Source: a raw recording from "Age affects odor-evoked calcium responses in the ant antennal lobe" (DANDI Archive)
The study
The authors image calcium in the antennal lobe of living clonal raider ants (Ooceraea biroi, clonal line B) during odour stimulation, and ask whether odour coding differs between nurse-like ants about two weeks old and forager-like ants about two months old. Five general odorants and two alarm pheromones were given at 3% or 48% in paraffin oil.

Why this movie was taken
It is one trial of that collection, not chosen for what it shows: a 60-day-old worker given 48% ethylpyrazine, a general odorant, triggered from 2.4 to 7.4 s. Another trial of the same odour in this ant is also in the set. GCaMP6s, brighter when calcium rises, labels Orco-positive olfactory sensory axons in the glomeruli. Right antennal lobe, two-photon; up is lateral, right is anterior (the picture may be rotated or mirrored). Top row: mean of 4 planes 25-70 µm deep; bottom row: mean of 4 planes 85-130 µm deep; glomeruli outside these planes are missed. Left: fluorescence; right: dF/F against the first 3 volumes (dark grey none, brighter a rise, black a fall). 40 volumes, 1.21 s apart, 0 to 47.18 s; 0.385 µm per pixel. Aligned in x and y only: depth shifts can cause flicker or mottling, and bleaching slow dimming.

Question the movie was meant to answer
Does calcium in the glomeruli change around the ethylpyrazine stimulus and, if so, where, when and for how long?

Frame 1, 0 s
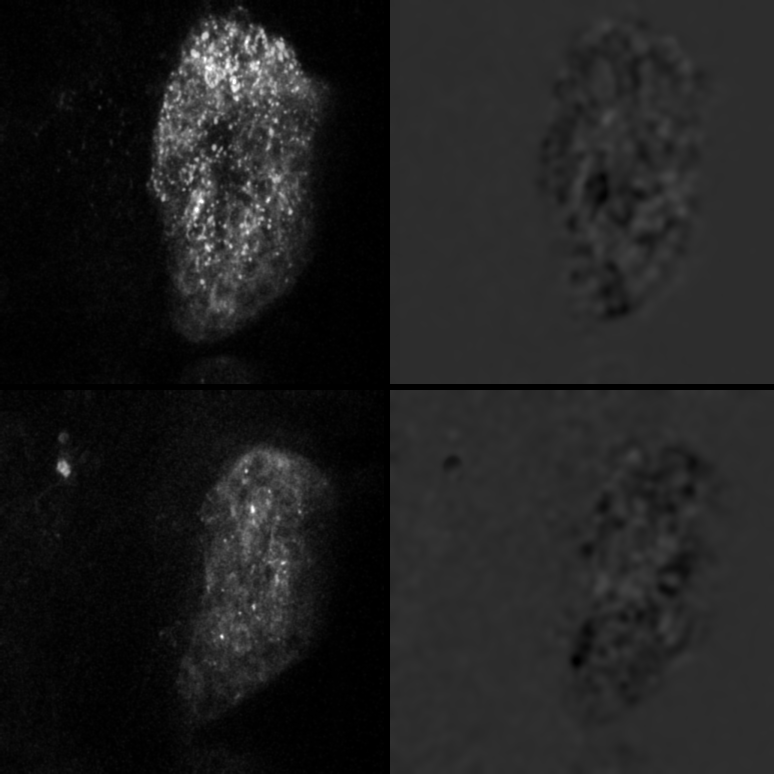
The antennal lobe is the ant's first odour relay. Olfactory sensory neurons in the antenna send their axons here, and in insects generally the axons expressing the same receptor converge on one glomerulus, where they synapse onto projection neurons and local interneurons. Clonal raider ants have roughly 500 glomeruli, so an odour's identity can be carried by which few of them become active. GCaMP6s sits in the Orco-positive axons, so its signal reports calcium entering sensory terminals when spikes arrive from the antenna: the lobe's input rather than its output. The experiment asks which terminals strong ethylpyrazine recruits in this old, forager-aged worker, and for how long.

The lobe is now at rest, before the odour trigger. Resting GCaMP6s outlines the packed neuropil, with bright puncta, probably axon varicosities and terminals, densest in the superficial lateral part; the deeper neuropil is dimmer and smoother. A small bright body posterior to the lobe in the deep planes may be a labelled cell body, though its identity is uncertain. No glomerulus stands out as active: dF/F shows only fine, slightly dark mottling in both depths, which fits small depth shifts or noise within the baseline volumes better than organised calcium change.

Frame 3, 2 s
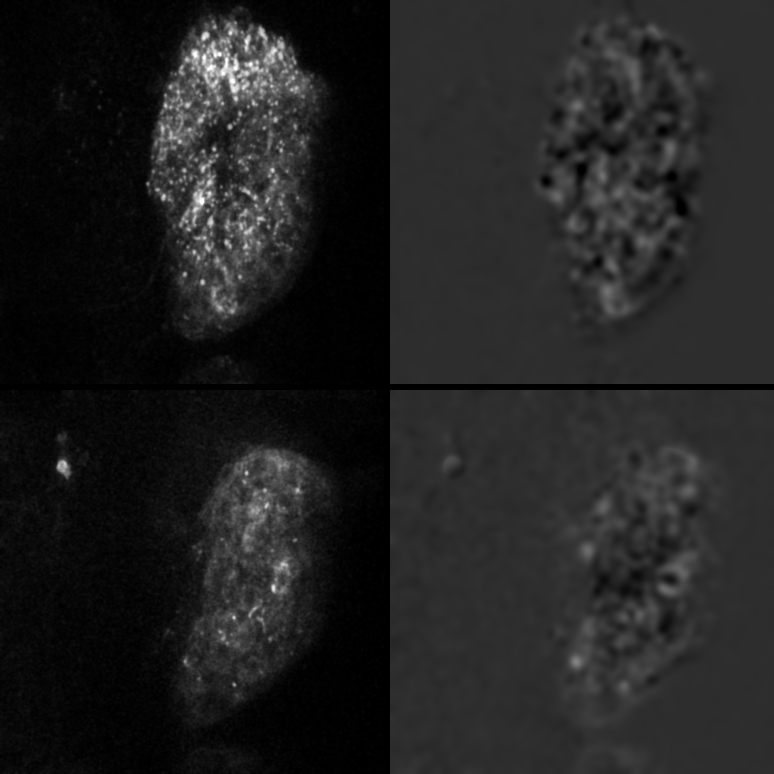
The sensory terminals still show no convincing odour response, although this volume is acquired right at the trigger, when vapour has probably barely reached the antenna, if at all. Rises and falls now sit side by side across both depths. In the deep neuropil, the brightest lateral punctum fades while a ring of puncta appears near the anterior edge, perhaps outlining a glomerulus. This swap of one set of varicosities for another suggests that the brain moved slightly in depth, bringing different axon segments into the imaged planes. Body or gut movements could do this in a living ant, though the cause cannot be seen here.

The small medial superficial patch that brightens is the most glomerulus-like change. It was dark in the two preceding volumes, however, and its gain is no larger than the surrounding mottling, so it needs to persist before it counts as calcium entry. Because this volume is part of the baseline, motion here will also colour later dF/F.

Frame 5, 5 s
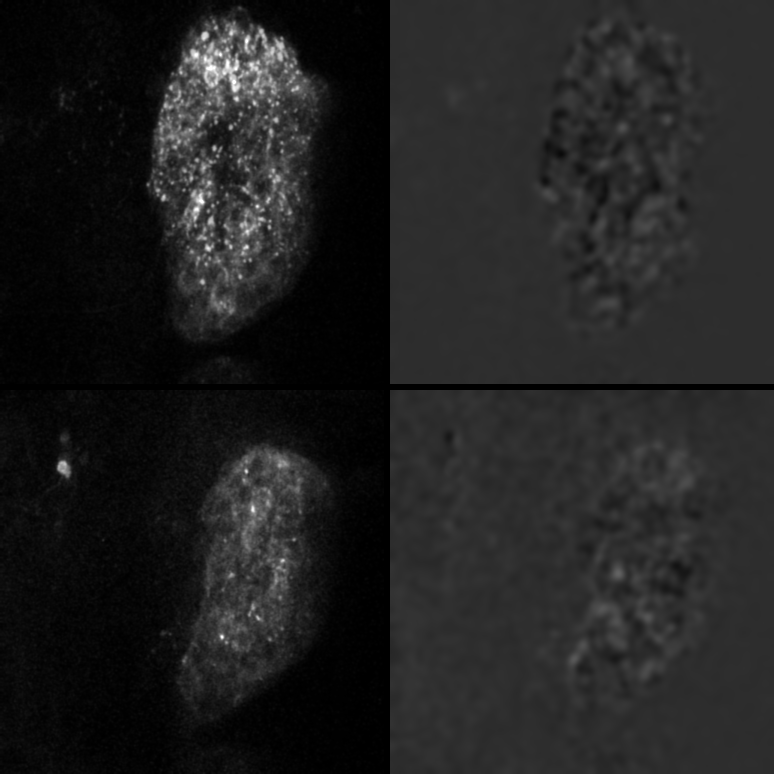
The sensory terminals still show no clear response about 2.4 s after the odour trigger. What changed is the tissue's position: the shifted pattern lasted one more volume, then largely reversed. In the deep neuropil, the anterior ring of puncta disappears and the bright lateral punctum returns, while the strong dF/F mottling subsides at both depths. Varicosities trading places and then trading back fits the brain moving in depth and returning better than calcium entering and being cleared.

The medial superficial patch outlasted one volume but faded mostly in step with this return, so it was probably motion too. A faint, broader rise now appears in the anteromedial superficial neuropil, roughly glomerulus-sized. It could be an early, weak input, but it barely exceeds the remaining mottling. GCaMP6s generally reports strong firing within a second, so either vapour has arrived late or ethylpyrazine is driving few of the terminals in these planes.

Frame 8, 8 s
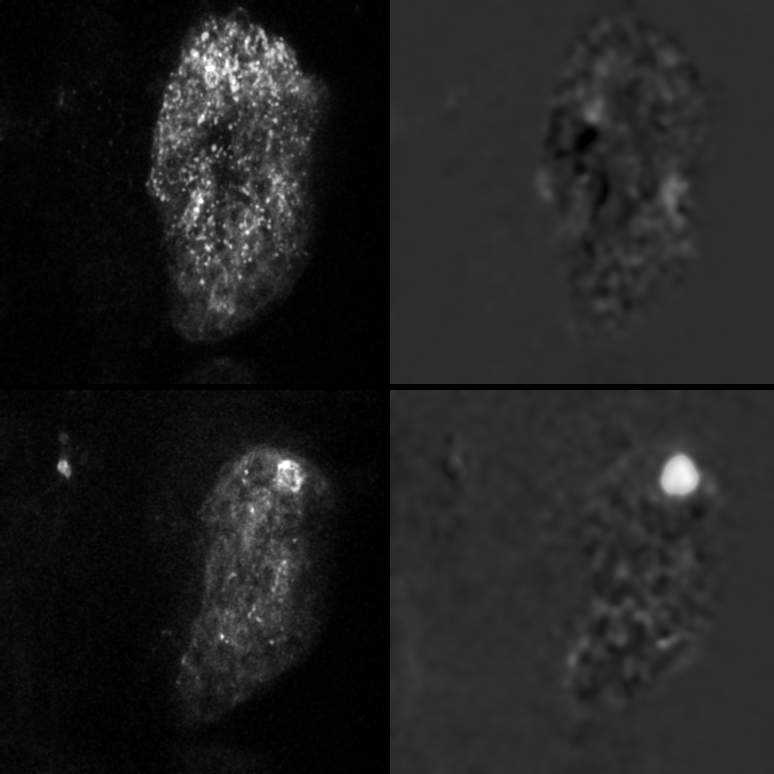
Ethylpyrazine is now driving calcium strongly into the terminals of one anterolateral glomerulus in the deep neuropil. Its response starts between 2.4 and 3.6 s after the trigger, then grows over the next two volumes while neighbouring varicosities hold their places, so calcium entry explains it far better than motion. At its centre fluorescence is about 70% above baseline at 6 s and roughly triple baseline at 8 s, about 1 s after the trigger ends, perhaps because odour lingers, the axons keep firing or GCaMP6s is slow. The late onset probably includes vapour delivery time.

GCaMP6s is brightest in a ring of puncta, suggesting that active terminals cluster around the glomerulus's rim. In honeybees, sensory axons from basiconic sensilla likewise keep mainly to the outer parts of their glomeruli (PMC4148592). Such confined strong input fits sparse recruitment, at least within these planes.

Two weaker rises appear in the superficial neuropil with the odour. A small patch on the posterolateral side of the lobe's dark centre gains about 20% at 6 s and 30% by 8 s, and a patch near the anterior edge gains 20-30% from 7 s. Both could be weak sensory input, but a dark area adjoins the posterolateral patch, so a slight shift cannot yet be excluded.

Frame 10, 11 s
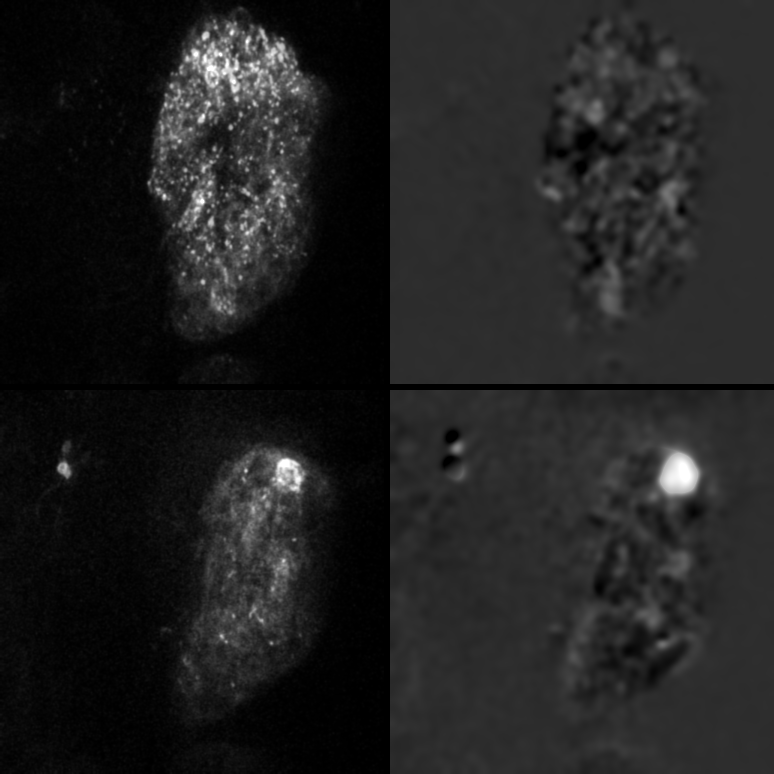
The anterolateral glomerulus's terminals are still gaining calcium about 3.5 s after the trigger ended. Its fluorescence climbs roughly another 13% over the two new volumes, so the response has not yet reached its plateau, and its dF/F now touches the top of the display range. GCaMP6s alone should not keep rising this long if firing had stopped promptly, so lingering vapour or continued axon firing probably contributes; a calcium signal cannot separate these. The bright rim of terminals remains in place, with its centre somewhat more filled.

No second glomerulus responds as strongly. A faint rim around the territory just posterior to the active glomerulus shows for one volume, then blurs. The brain is probably shifting again: the presumed posterior cell body develops paired dark and bright edges, as a displaced object would, while mottling strengthens throughout the superficial neuropil. The medial superficial patch reappears with this shift, as it did before odour onset, which favours motion there. The two weak superficial rises persist, the anterior one at about 30% above baseline and the posterolateral one at a similar level after a one-volume dip. Weak input at both is possible, though the shift makes it hard to judge.

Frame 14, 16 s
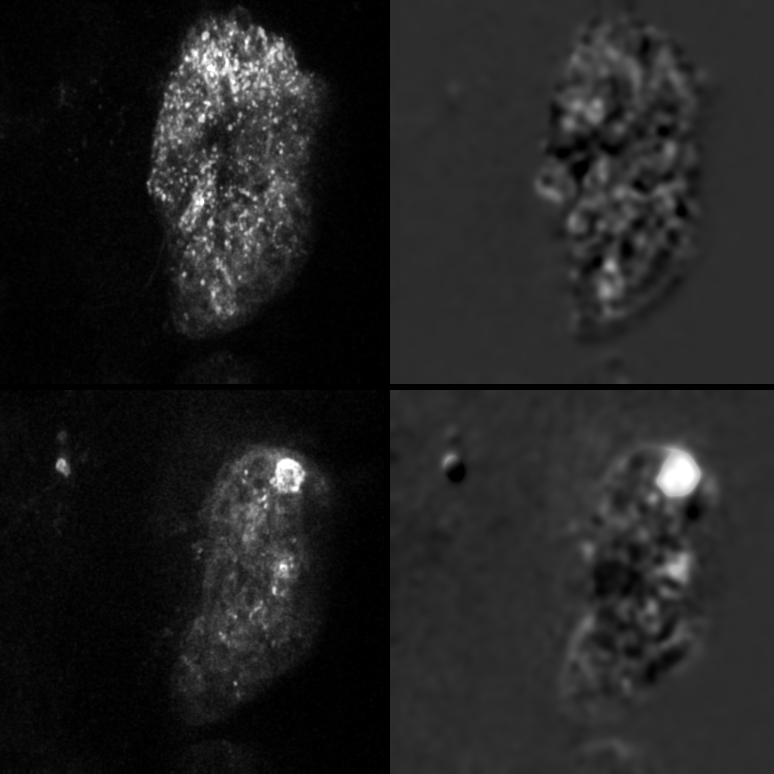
The anterolateral glomerulus keeps gaining calcium after the odour and levels off about 7-8 s after the trigger ended. Its fluorescence dips slightly at 12 s, then climbs about 15% above its 11 s level by 15-16 s. Part of the last step could come from the brain shifting, but most of the gain is already present at 15 s, when the mottling eases and the posterior body almost regains its baseline position, which rules out motion as the source of the response. Terminal calcium that peaks so long after the trigger goes beyond what GCaMP6s decay alone would usually give, so firing probably continues, driven by lingering odour or slow receptor deactivation.

A second deep patch, at the anterior edge farther medially, stays weakly raised throughout. Its puncta sharpen at 16 s, just as mottling surges at both depths and the posterior body shifts, so that increase is probably motion; the weaker rise beneath could be calcium or depth drift.

The superficial anterior rise remains visible through 15 s before the shift weakens it. The small posterolateral superficial patch holds about 30% above baseline through all four volumes, including the displaced one, which makes weak, lasting input there more likely than movement.

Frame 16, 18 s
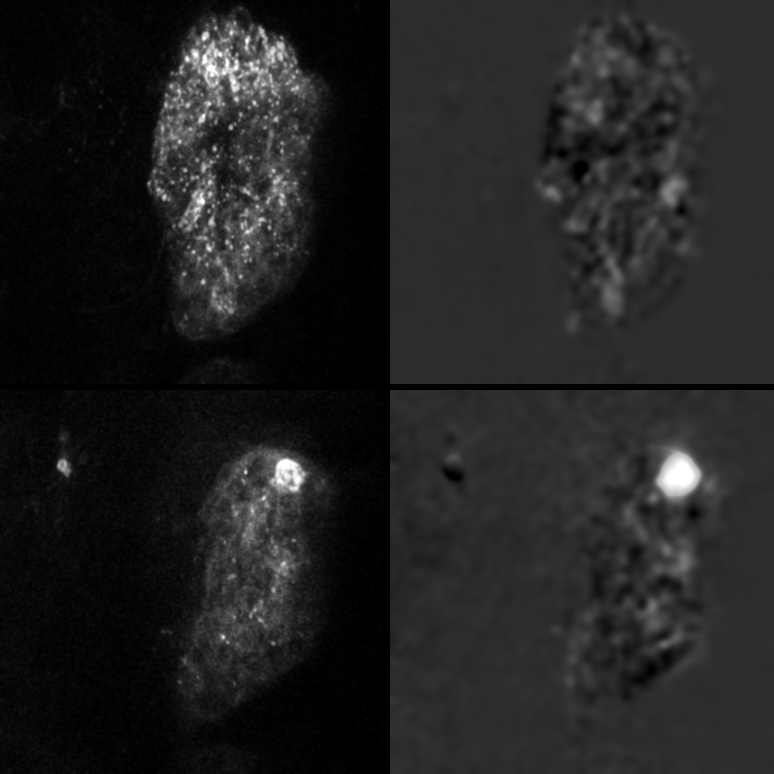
The anterolateral glomerulus still holds strong calcium in its sensory terminals about 11 s after the trigger ended. Its dF/F stays near the top of the display range and its rim stays bright, so a small decline cannot be excluded, but there is no clear shut-off. The response outlasts another bout of tissue movement, which again points to continuing input from the antenna.

The brain stays displaced at 17 s, then largely settles at 18 s as mottling eases at both depths. The more medial deep anterior puncta fade with it, much as the ring of puncta did before odour onset, so most of that increase was motion; only a faint rise remains.

The superficial anterior rise re-emerges as a smooth, glomerulus-sized patch. It lies roughly above the fading deep puncta, so labelled axons moving in depth could explain the exchange, although weak calcium masked by motion remains possible. The medial superficial patch also dims but persists, leaving drift or weak input unresolved.

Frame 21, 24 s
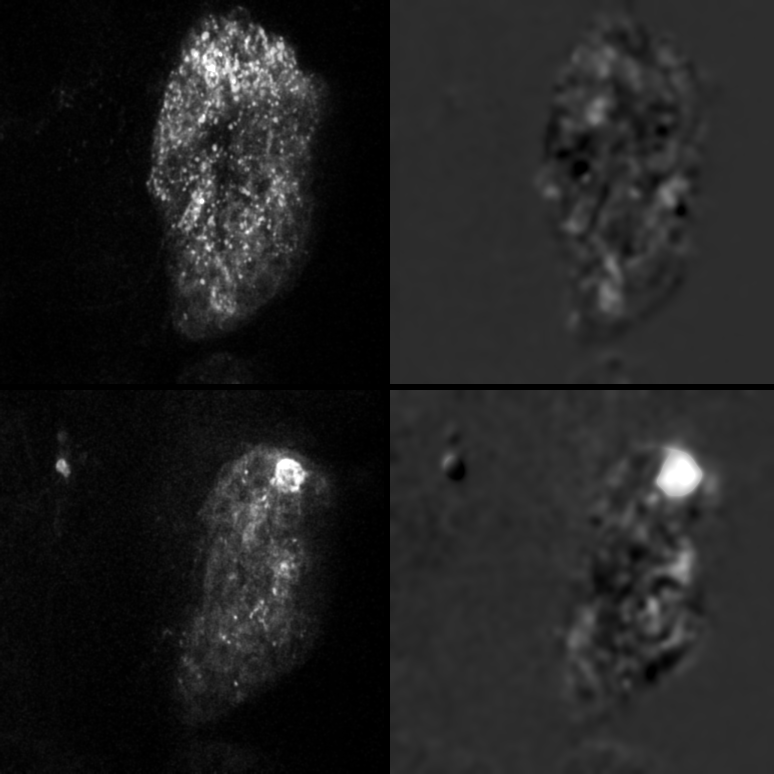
The anterolateral glomerulus still holds strong calcium in its sensory terminals nearly 17 s after the trigger ended. Its rim stays bright and its fluorescence stays near its highest level in every volume, so the input has not shut off and no adaptation shows. Lingering vapour or prolonged receptor activation remain the likeliest causes.

The weak superficial patches now separate. The anterior one stays smooth and glomerulus-sized, about 50% above baseline from 19 to 23 s, when superficial mottling is weak. In the volume just before the response began, with the brain in a similar position, it was at baseline, which makes a weak, sustained calcium response plausible, though slow depth drift is not excluded. The posterolateral one holds a steady 25-35% rise throughout, as weak lasting input would. The medial one nearly vanishes at 22 s and returns as mottling rises, so it is probably mostly motion.

At 24 s the brain seems to shift again: the posterior body regains paired edges, the superficial anterior patch weakens and the deep anterior puncta sharpen. Those deep puncta therefore still follow movement more than odour.

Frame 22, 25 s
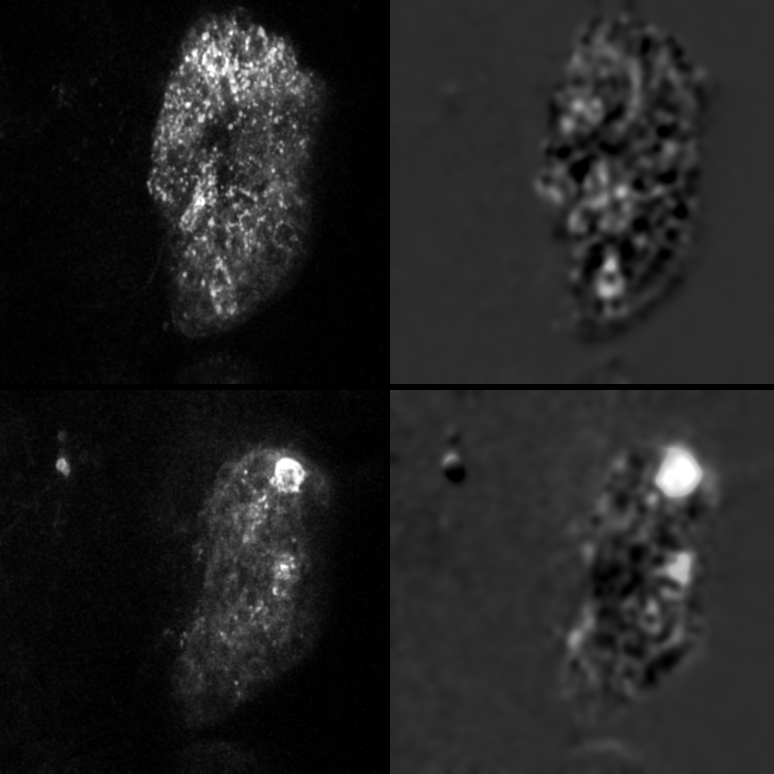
The anterolateral glomerulus still holds strong calcium in its sensory terminals about 18 s after the trigger ended, even as the brain makes one of its larger excursions so far. Its dF/F keeps nearly the same extent and brightness, and its fluorescence is the highest so far, about 5% up. Its rim gains slightly on its centre, probably because a slightly different section through the same active terminals is being imaged, although the brightest rim terminals are at the top of the display range.

Elsewhere the change is mostly movement. Sharp rises and falls now sit side by side throughout the superficial neuropil, an elongated bundle, probably of axons, stands out near its posterior edge, and ring-like outlines appear anteromedially, as if other glomerular rims had entered the planes. The posterior body's paired edges also strengthen. The deep anterior puncta condense into a compact patch with this shift, and a few bright puncta appear at the deep lobe's posteromedial margin, probably axons carried into the planes. The medial superficial patch becomes a ring bordered by dark spots, so none of these is good evidence for new odour input. The superficial anterior patch falls back to baseline in this displaced section, whereas the posterolateral patch keeps most of its rise.

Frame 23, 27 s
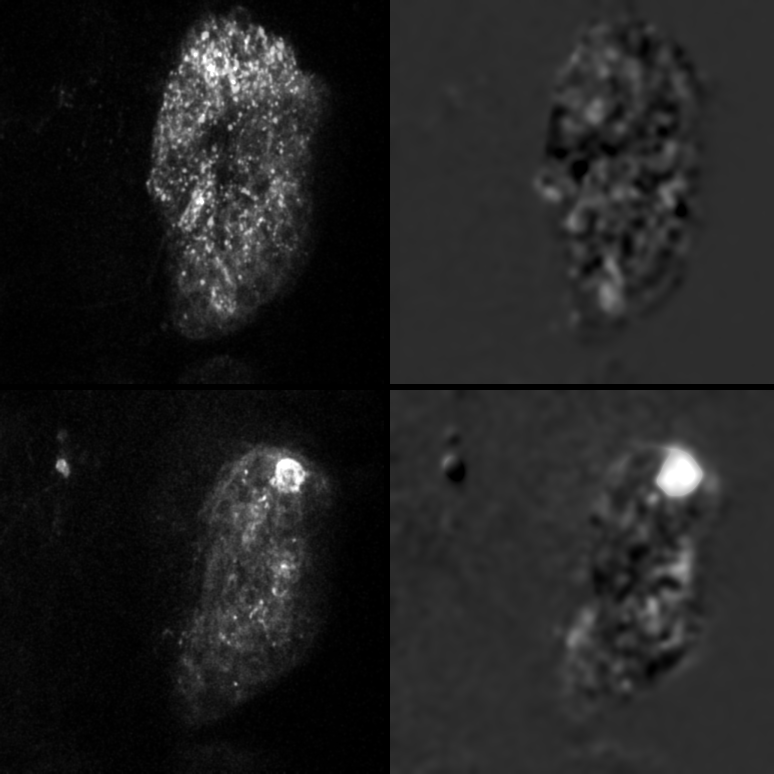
The anterolateral glomerulus still holds strong calcium in its sensory terminals about 19 s after the trigger ended, while the brain moves partway back from its excursion. Its beaded rim around a darker centre is almost unchanged, so the same terminals stay active as the section through them shifts slightly. The dF/F there stays near the top of its range, so slow adaptation could still be hidden.

Elsewhere the tissue is settling. Superficial mottling softens, the posterior axon bundle becomes less distinct, and the compact deep anterior patch breaks into a weaker streak with separate puncta, reversing as motion would. The puncta at the deep posteromedial margin also dim. The medial superficial ring blurs into a dimmer patch. The posterior body keeps a dark edge, so the brain has not fully returned to its baseline position. A weak, irregular rise of about 25% is visible again at the superficial anterior edge, but it lies beside a dark spot and in this volume does not by itself strengthen the case for a second response.

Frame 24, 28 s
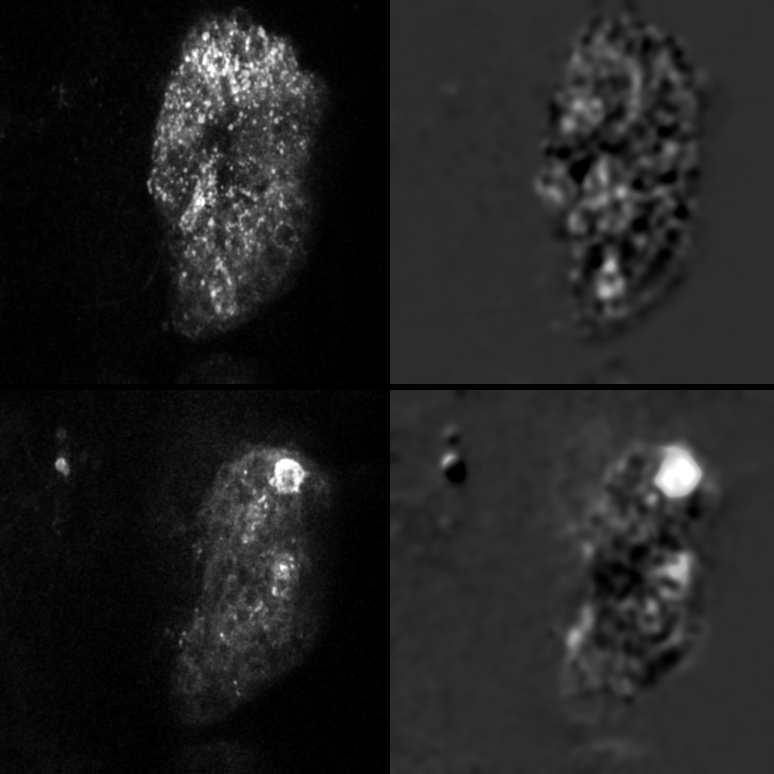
The anterolateral glomerulus still holds strong calcium in its sensory terminals about 20 s after the trigger ended, although the brain has swung away again. Its dF/F keeps the same extent near the top of the range, and its centre looks slightly darker against the rim, as it did at 25 s, so the same active terminals are probably being sectioned at a slightly different level.

The rest of the lobe also returns to roughly its 25 s pattern. The posterior axon bundle stands out again, the medial superficial patch sharpens into a ring beside dark spots, the deep anterior puncta condense into a compact patch, and the puncta at the deep posteromedial margin brighten to their strongest yet. Patterns that recur together at both depths suggest the brain is moving back and forth between similar positions, perhaps driven by body or gut movements, rather than several glomeruli gaining input at once. The weak superficial anterior rise is broken up by dark spots, so it again cannot be judged.

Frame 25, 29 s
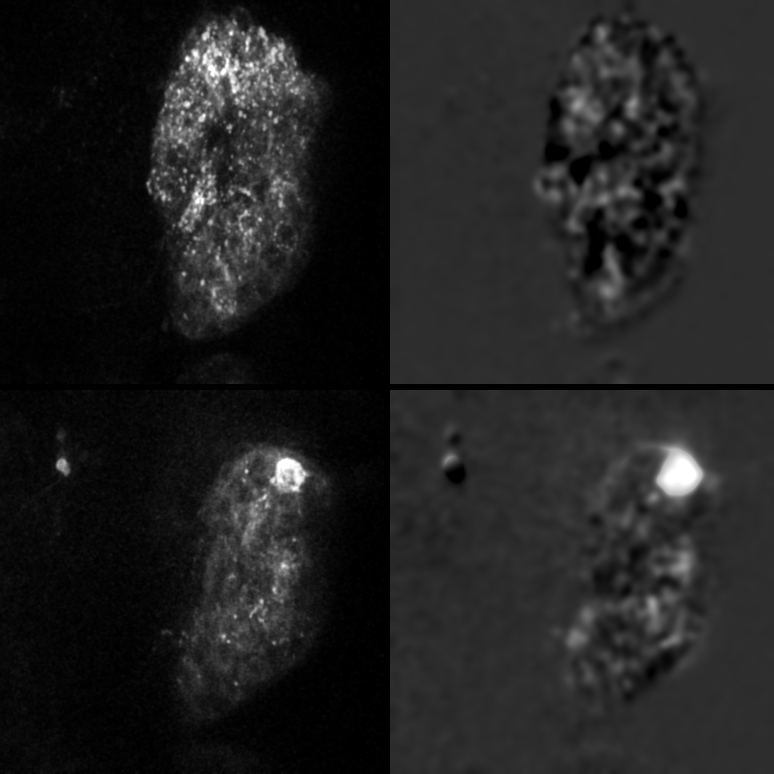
The anterolateral glomerulus still holds strong calcium in its sensory terminals about 22 s after the trigger ended. Its dF/F stays near the top of its range, and its bright terminals keep their beaded rim around a darker centre while the surrounding tissue shifts, so motion is not the source of the signal. A thin raised line now runs along the deep lobe's lateral edge from this glomerulus; after one volume it could be a labelled axon entering the planes or the displaced lobe margin.

The brain has moved again, but not simply back. In the deep neuropil the compact anterior patch breaks up and mottling softens, whereas in the superficial neuropil dark patches enlarge along the posterior edge and beside the medial patch, whose ring becomes a streak. The two depths are therefore not shifting alike, perhaps because the tissue tilts or moves partway through a volume, which qualifies the picture of it swinging between two positions. No new strong response appears, and the small posterolateral superficial patch keeps its 25-35% rise.

